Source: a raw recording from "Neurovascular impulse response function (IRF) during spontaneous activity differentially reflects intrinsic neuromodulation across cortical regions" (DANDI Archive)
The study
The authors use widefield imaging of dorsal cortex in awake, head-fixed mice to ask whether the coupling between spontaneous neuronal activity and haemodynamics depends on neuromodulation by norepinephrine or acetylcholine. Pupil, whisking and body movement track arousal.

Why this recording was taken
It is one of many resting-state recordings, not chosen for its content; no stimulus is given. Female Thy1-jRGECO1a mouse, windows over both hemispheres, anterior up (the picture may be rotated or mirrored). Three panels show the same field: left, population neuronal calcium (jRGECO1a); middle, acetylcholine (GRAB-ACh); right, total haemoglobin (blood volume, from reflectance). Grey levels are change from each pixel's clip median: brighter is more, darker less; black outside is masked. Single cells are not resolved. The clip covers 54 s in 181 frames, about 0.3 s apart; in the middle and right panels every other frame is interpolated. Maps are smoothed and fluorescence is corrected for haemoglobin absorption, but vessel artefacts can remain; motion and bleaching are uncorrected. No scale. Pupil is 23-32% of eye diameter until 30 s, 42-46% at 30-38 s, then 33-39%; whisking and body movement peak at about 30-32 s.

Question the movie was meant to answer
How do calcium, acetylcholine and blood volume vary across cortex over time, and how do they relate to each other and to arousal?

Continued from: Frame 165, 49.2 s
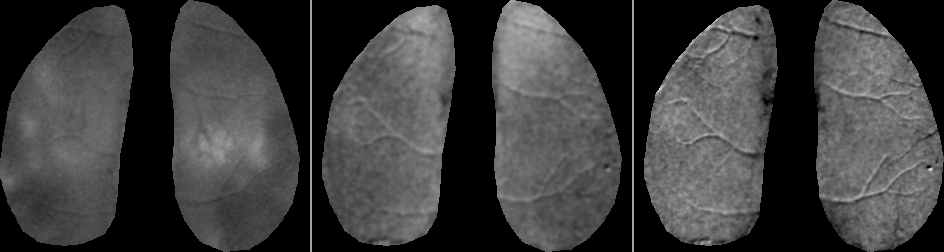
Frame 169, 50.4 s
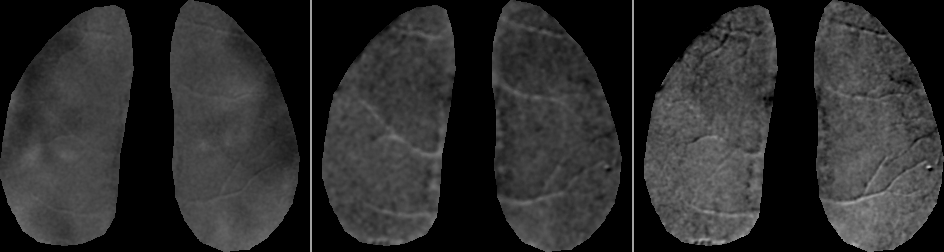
Cholinergic release in medial frontal cortex probably ends, and the cortex slips back into a quiet state. GRAB-ACh loses its frontal advantage on both sides by 49.8 s, while blood volume is still slightly raised; this favours a real fall in release with cholinesterase clearance. By 50.4 s acetylcholine is low everywhere, lowest in right frontal cortex, but frontal blood volume drops too, so this last step may be partly optical.

Central pyramidal populations shut down first: the right focus fades at 49.5 s, and its site is depressed by 49.8-50.1 s. Activity passes along the left lateral margin, from anterolateral neurons to a small lateral focus at 50.1 s, with no equal right partner. By 50.4 s both lateral margins are quiet and only faint, mirrored central foci remain, probably because shared drive has waned.

Posterior blood volume stays relatively high as frontal tissue darkens. This could be a delayed response to the central burst, or frontal constriction, but vessels fade and reappear within 0.6 s, so movement still contributes.

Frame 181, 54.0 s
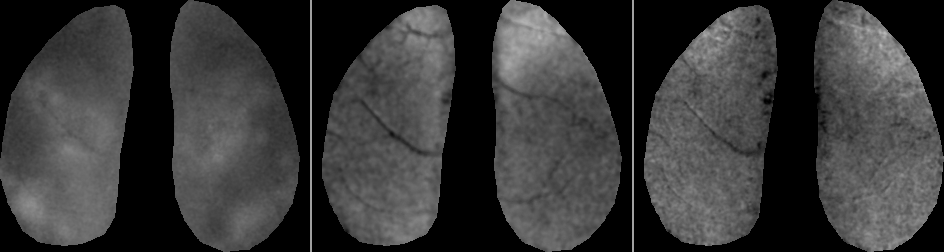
Cholinergic axons in medial frontal cortex probably release acetylcholine in repeated pulses, so my 50.4 s reading that release was ending was premature. GRAB-ACh rises there on both sides at 51.0 s, just after both central foci fire at 50.7 s, and stays up to 51.6 s. It fades by 52.2 s, reaches a deep low at 53.4 s, then surges by 54.0 s, strongest on the right. Blood volume falls with it at 52.8 s, so part of that drop may be optical, but it has partly recovered by 53.4 s while acetylcholine is still lower. Frontal blood volume also rises at 54.0 s, so the surge's size is uncertain.

Pyramidal activity shifts in step: after the 50.7 s burst a small right central focus remains at 51.3-51.6 s, the lateral margins fire intensely at 53.4 s beside depressed inner patches, and central populations take over at 53.7 s, with posterolateral ones by 54.0 s. As at 48.0-48.6 s, lateral firing accompanies low acetylcholine and central activity its rise. A shared arousal or movement fluctuation could explain this, without proving that acetylcholine drives the switch.

Blood volume copies neither map closely, although central cortex modestly exceeds frontal cortex at 51.6 s, about 1 s after the central burst.

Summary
Pyramidal populations drive one another through recurrent, callosal and thalamic input, while basal forebrain axons release acetylcholine and vessels respond more slowly. From 0 to 27 s, with a small pupil, calcium shifted among lateral, posterior and central cortex, often mirrored across the midline, with wide bursts at 3.3, 9.3, 12.9, 15.3, 21.0 and 23.4 s and near-silence at 12.3 s. Acetylcholine rose in medial frontal cortex from 27.6 s, as whisking and movement increased and before the pupil dilated. Central cortex, probably limb and trunk somatosensory areas, fired intensely from 29.1 s and continued in shrinking bouts until about 38.4 s. Central blood volume peaked near 31.2 s, then general volume fell and stayed low around later bouts. Frontal acetylcholine dipped and recovered with the bouts and collapsed by 39.0 s. Afterwards lateral activity alternated with central bouts at 41.4, 43, 43.8, 48.6, 50.7 and 53.7 s, each with a frontal acetylcholine rise.

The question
The movie answers this partly. Calcium is a fast mosaic, acetylcholine is most distinctive in medial frontal cortex, and blood volume is slower and more diffuse. Outside 27-40 s, frontal acetylcholine follows central calcium by 0-0.3 s (r about 0.65), and still does (r about 0.5) after blood volume is accounted for; two other recordings of this mouse agree. Both track whisking, central calcium most closely. Blood volume contains a large general part, but central volume relative to frontal follows central calcium by about 1.2 s at rest, during the bout and afterwards (r about 0.5-0.95), with similar gain. Local coupling therefore probably persists; it looks weaker after 33 s mainly because volume falls generally, about 1.6 µM below what the first burst predicts. Shared vessels (31.2, 39.9 s) make acetylcholine outside frontal cortex uncertain. One arousal bout, no norepinephrine measurement and movement artefact leave neuromodulatory control unproven.

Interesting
1. Frontal acetylcholine pulses accompany central bursts, often with raised movement, even when the pupil is small (3.6, 9.6, 13.2, 21.0 s). Basal forebrain and somatosensory cortex may share a movement-linked command. The 23.4 s burst without a pulse, and the release at 27.6 s before the burst, show that they can separate. I am fairly confident of the association, not of its cause. Frame-resolved movement records, an acetylcholine-insensitive sensor and silencing of cholinergic neurons would test this.

2. After the main bout (33.9-39 s) general blood volume falls while central cortex keeps its advantage over frontal cortex. Norepinephrine constriction redistributing blood toward active cortex, proposed in other work [PMC12516802], vascular undershoot or brain movement could explain it. My confidence is low to moderate. Arteriole diameters in both areas with a norepinephrine sensor and adrenergic blockade would separate these.

3. Midline vessels darken during central bouts (29.4-30.6, 34.2, 41.4, 43.8, 48.6 s). Draining and meningeal veins lose blood early at locomotion onset in other mice, perhaps making room for cortical inflow [PMC11931294]. My confidence is moderate, as movement could mimic it. Two-photon measurement of vein diameter with motion correction would test this.

